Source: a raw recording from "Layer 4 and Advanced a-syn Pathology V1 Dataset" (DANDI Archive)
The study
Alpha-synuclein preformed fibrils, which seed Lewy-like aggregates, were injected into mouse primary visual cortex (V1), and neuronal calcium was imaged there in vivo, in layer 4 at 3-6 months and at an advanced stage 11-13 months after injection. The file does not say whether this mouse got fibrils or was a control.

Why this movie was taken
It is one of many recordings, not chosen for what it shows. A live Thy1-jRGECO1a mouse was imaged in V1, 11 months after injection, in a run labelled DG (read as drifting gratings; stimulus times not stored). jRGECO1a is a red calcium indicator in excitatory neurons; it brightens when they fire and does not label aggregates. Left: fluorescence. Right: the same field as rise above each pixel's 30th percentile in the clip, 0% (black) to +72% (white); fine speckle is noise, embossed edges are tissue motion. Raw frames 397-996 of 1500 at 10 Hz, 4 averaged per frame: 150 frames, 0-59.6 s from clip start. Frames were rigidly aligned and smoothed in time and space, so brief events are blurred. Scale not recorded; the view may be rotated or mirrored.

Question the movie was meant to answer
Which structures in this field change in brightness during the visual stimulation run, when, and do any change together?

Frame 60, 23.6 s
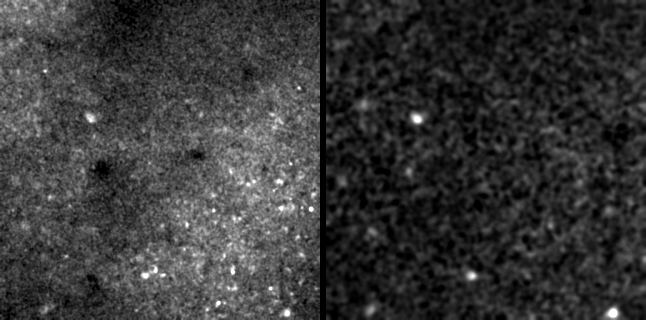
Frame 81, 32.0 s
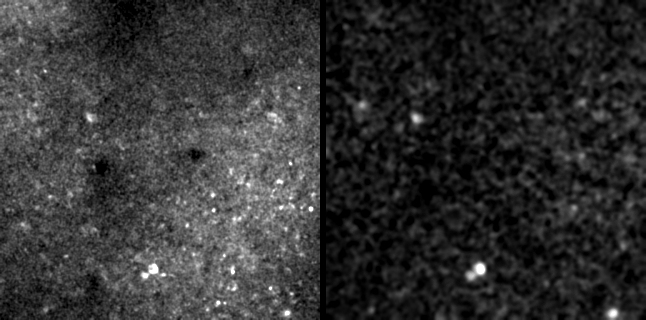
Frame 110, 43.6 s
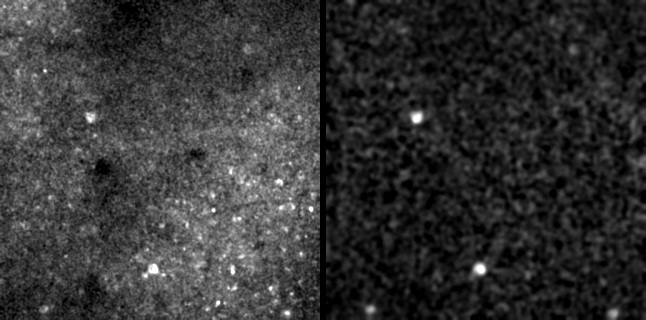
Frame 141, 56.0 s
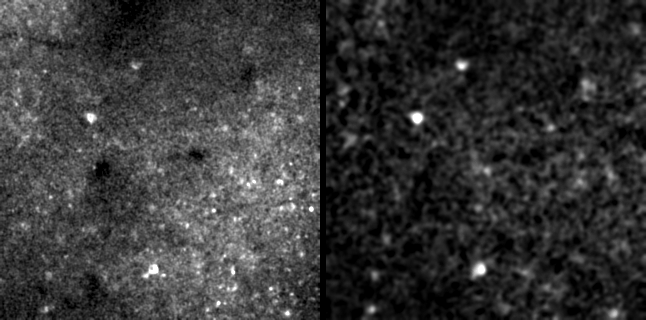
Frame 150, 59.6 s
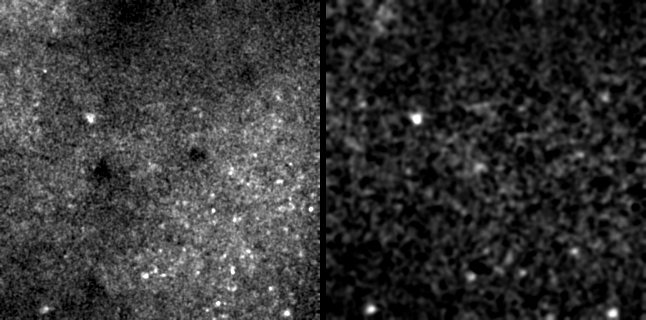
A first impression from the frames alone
A neighbour cell holds calcium raised for about 5 s across a full cycle while the touching ringed cell flashes on and off. Seen: the kymograph shows a continuous low band at the neighbour's position from about 50 to 55 s. The ringed cell's separate flashes lie beside it, and the close-ups at 50.8, 52.4 and 54.4 s show the small body brighter than the ringed cell. Elsewhere (4.8 s, 23.6 s) the small body clears in a second or two. Established: indicator decay alone should not last 5 s. Inference: sustained spiking, a plateau state, or a transient clearance problem that begins with the off-beat event near 50 s. The independent timing also argues for two cells rather than one.

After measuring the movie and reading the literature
One cell stays bright while its neighbour flashes
In one mouse's visual cortex, a small calcium-reporting body stayed bright for about 5-6 seconds, once in a minute, while the cell touching it flashed; 2 of 56 other active spots also stayed up and the signal then fell at its usual speed, so repeated firing in a busy spell fits better than a calcium-removal fault, though the cause is untested.

At the edge of the puncta-rich tissue a small round body touches a larger ringed cell. Both usually brighten for a second or two, often on the field's rhythm of about 4 s. Once in this clip the small body stays bright from about 50 to 55 s while the ringed cell flashes. The observation holds: after separating the bodies, the small one is above half its maximum for 14 consecutive frames (126-139), and near 53.6 s it is about 0.8 while the ringed cell is at baseline. Spill-over cannot do that, and the independent timing supports two structures. The hold dips at 51.6 s and rises again, so it is not a flat plateau.

Averaging and smoothing do not create it from beats 2-4 s apart, but bursts about 1 s apart would merge. Continuous elevation is therefore not established. The excerpt covers 60 s of a 150 s run, so frequency is unknown.

Clearance failure is disfavoured. On pixels away from the ringed cell the signal falls after the hold as it does after short events, and published half-decay times for this indicator in such mice are 110-180 ms. The hold needs continuing drive. That this is spiking is inference; calcium imaging cannot exclude a plateau potential.

The body is not alone: 3 of 57 regions, itself included, stay above half maximum through 52.0-55.2 s, and 40 of 53 regions without long runs have a higher mean in the spell. In the other movies 10 of 12 runs of 5 s or more fall in raised field activity, 6 of 12 beyond a shift test. Against this, 54 of 57 regions did not hold, 6% of windows recruit as broadly, and the field mean falls near 54 s while the body stays up. The spell does not explain why this body held.

Movement or arousal is a natural suspect, since running raises V1 responses under gratings and tissue jitter is highest here. It is untested: no running or pupil data exist, and in the other movies motion is raised in only 4 of 12 long runs, none significant. Motion also raises a focus-shift rival. Quiet puncta lose about 12% of contrast while the body gains 31%, its place and size match its isolated events, and the touching cell is dark, so a focus shift is unlikely but not closed.

Injection status is not given and no source paper was found, so nothing ties the hold to fibrils. Nearest opened paper: PMC5030095. What remains is one real, fairly ordinary event of unknown trigger.

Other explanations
1. AXIAL MOTION, about 10% as main cause. For: residual shift speed is 0.185 px in 50-56.5 s against 0.078 elsewhere, and the static-pattern match is lowest there (circular-shift p 0.013 for the body's hold); quiet puncta lose about 12% of contrast at 52.8-54 s. Against: the body gains to 1.31 while 52 quiet puncta have median 0.88, maximum 1.21; centroid within about 0.7 px and size similar to its isolated events; the touching cell is at baseline; the body is back at zero near 57 s while the pattern match is still lowered. No volume or second colour, so it cannot be closed. The first reader's own refutation, similar holds whenever the field moves, cannot be tested because the clip has one strong motion spell.

2. STIMULUS TUNING (preferred grating longer, or two in sequence), about 8% as sole cause; stimulus times absent.

3. PLATEAU POTENTIAL or dendritic event, about 6%; not separable from spiking here. The size suggests a small soma or a process, and scale is unknown.

4. CLEARANCE FAILURE or fibril pathology, about 3%. Normal decay afterwards, dip and second rise within the hold. A fault that recovered exactly at the end is not excluded.

5. SPILL-OVER, under 2%. SMOOTHING of beats 2-4 s apart, under 2%.

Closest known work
NEAREST: PMC5030095 (opened, passages). In mouse V1 during drifting gratings, locomotion raises mean excitatory dF/F from 0.07 to 0.12, and 47% of excitatory neurons are locomotion responsive. Same: state-like rise in some but not all V1 excitatory cells under visual stimulation. Differs: running measured, GCaMP6f, no fibril study. What is left as new is only the single example of a hold in one of two touching bodies; the behavioural state here is not measured.

PMC6181368 (opened, passages): Thy1-jRGECO1a in V1, mean half-decay 110-180 ms. Same indicator and area; so indicator decay alone should not last 5 s. Differs: anaesthetised, 29 Hz, no fibrils.

PMC8643497 (opened, passages): 9 months after striatal fibrils, S1 shows raised activity, stronger whisking responses and correlations, but unaltered transient kinetics. Same: late-stage fibril cortex. Differs: S1, striatal injection, controls. It gives no support to slow clearance.

PMC7318612 (search abstract only, not opened): axial motion artefacts in behaving animals; relevant to rival 1.

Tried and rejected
My first reading, that holds go with tissue motion, was tested in 5 other movies and dropped as a general claim: speed raised in 4 of 12 long runs, none significant; ROI-motion correlation across movies -0.12 to 0.20, against 0.34 here. Left-panel NMF used clipped pixels and was repeated on unsaturated right-panel pixels. Slow decay tested and rejected. Spill-over, wholesale axial shift and time smoothing tested. Light leak: the darkest vessel varies by at most 6%. A search for slow calcium decay in synuclein mice found nothing closer. First script failed on an import.

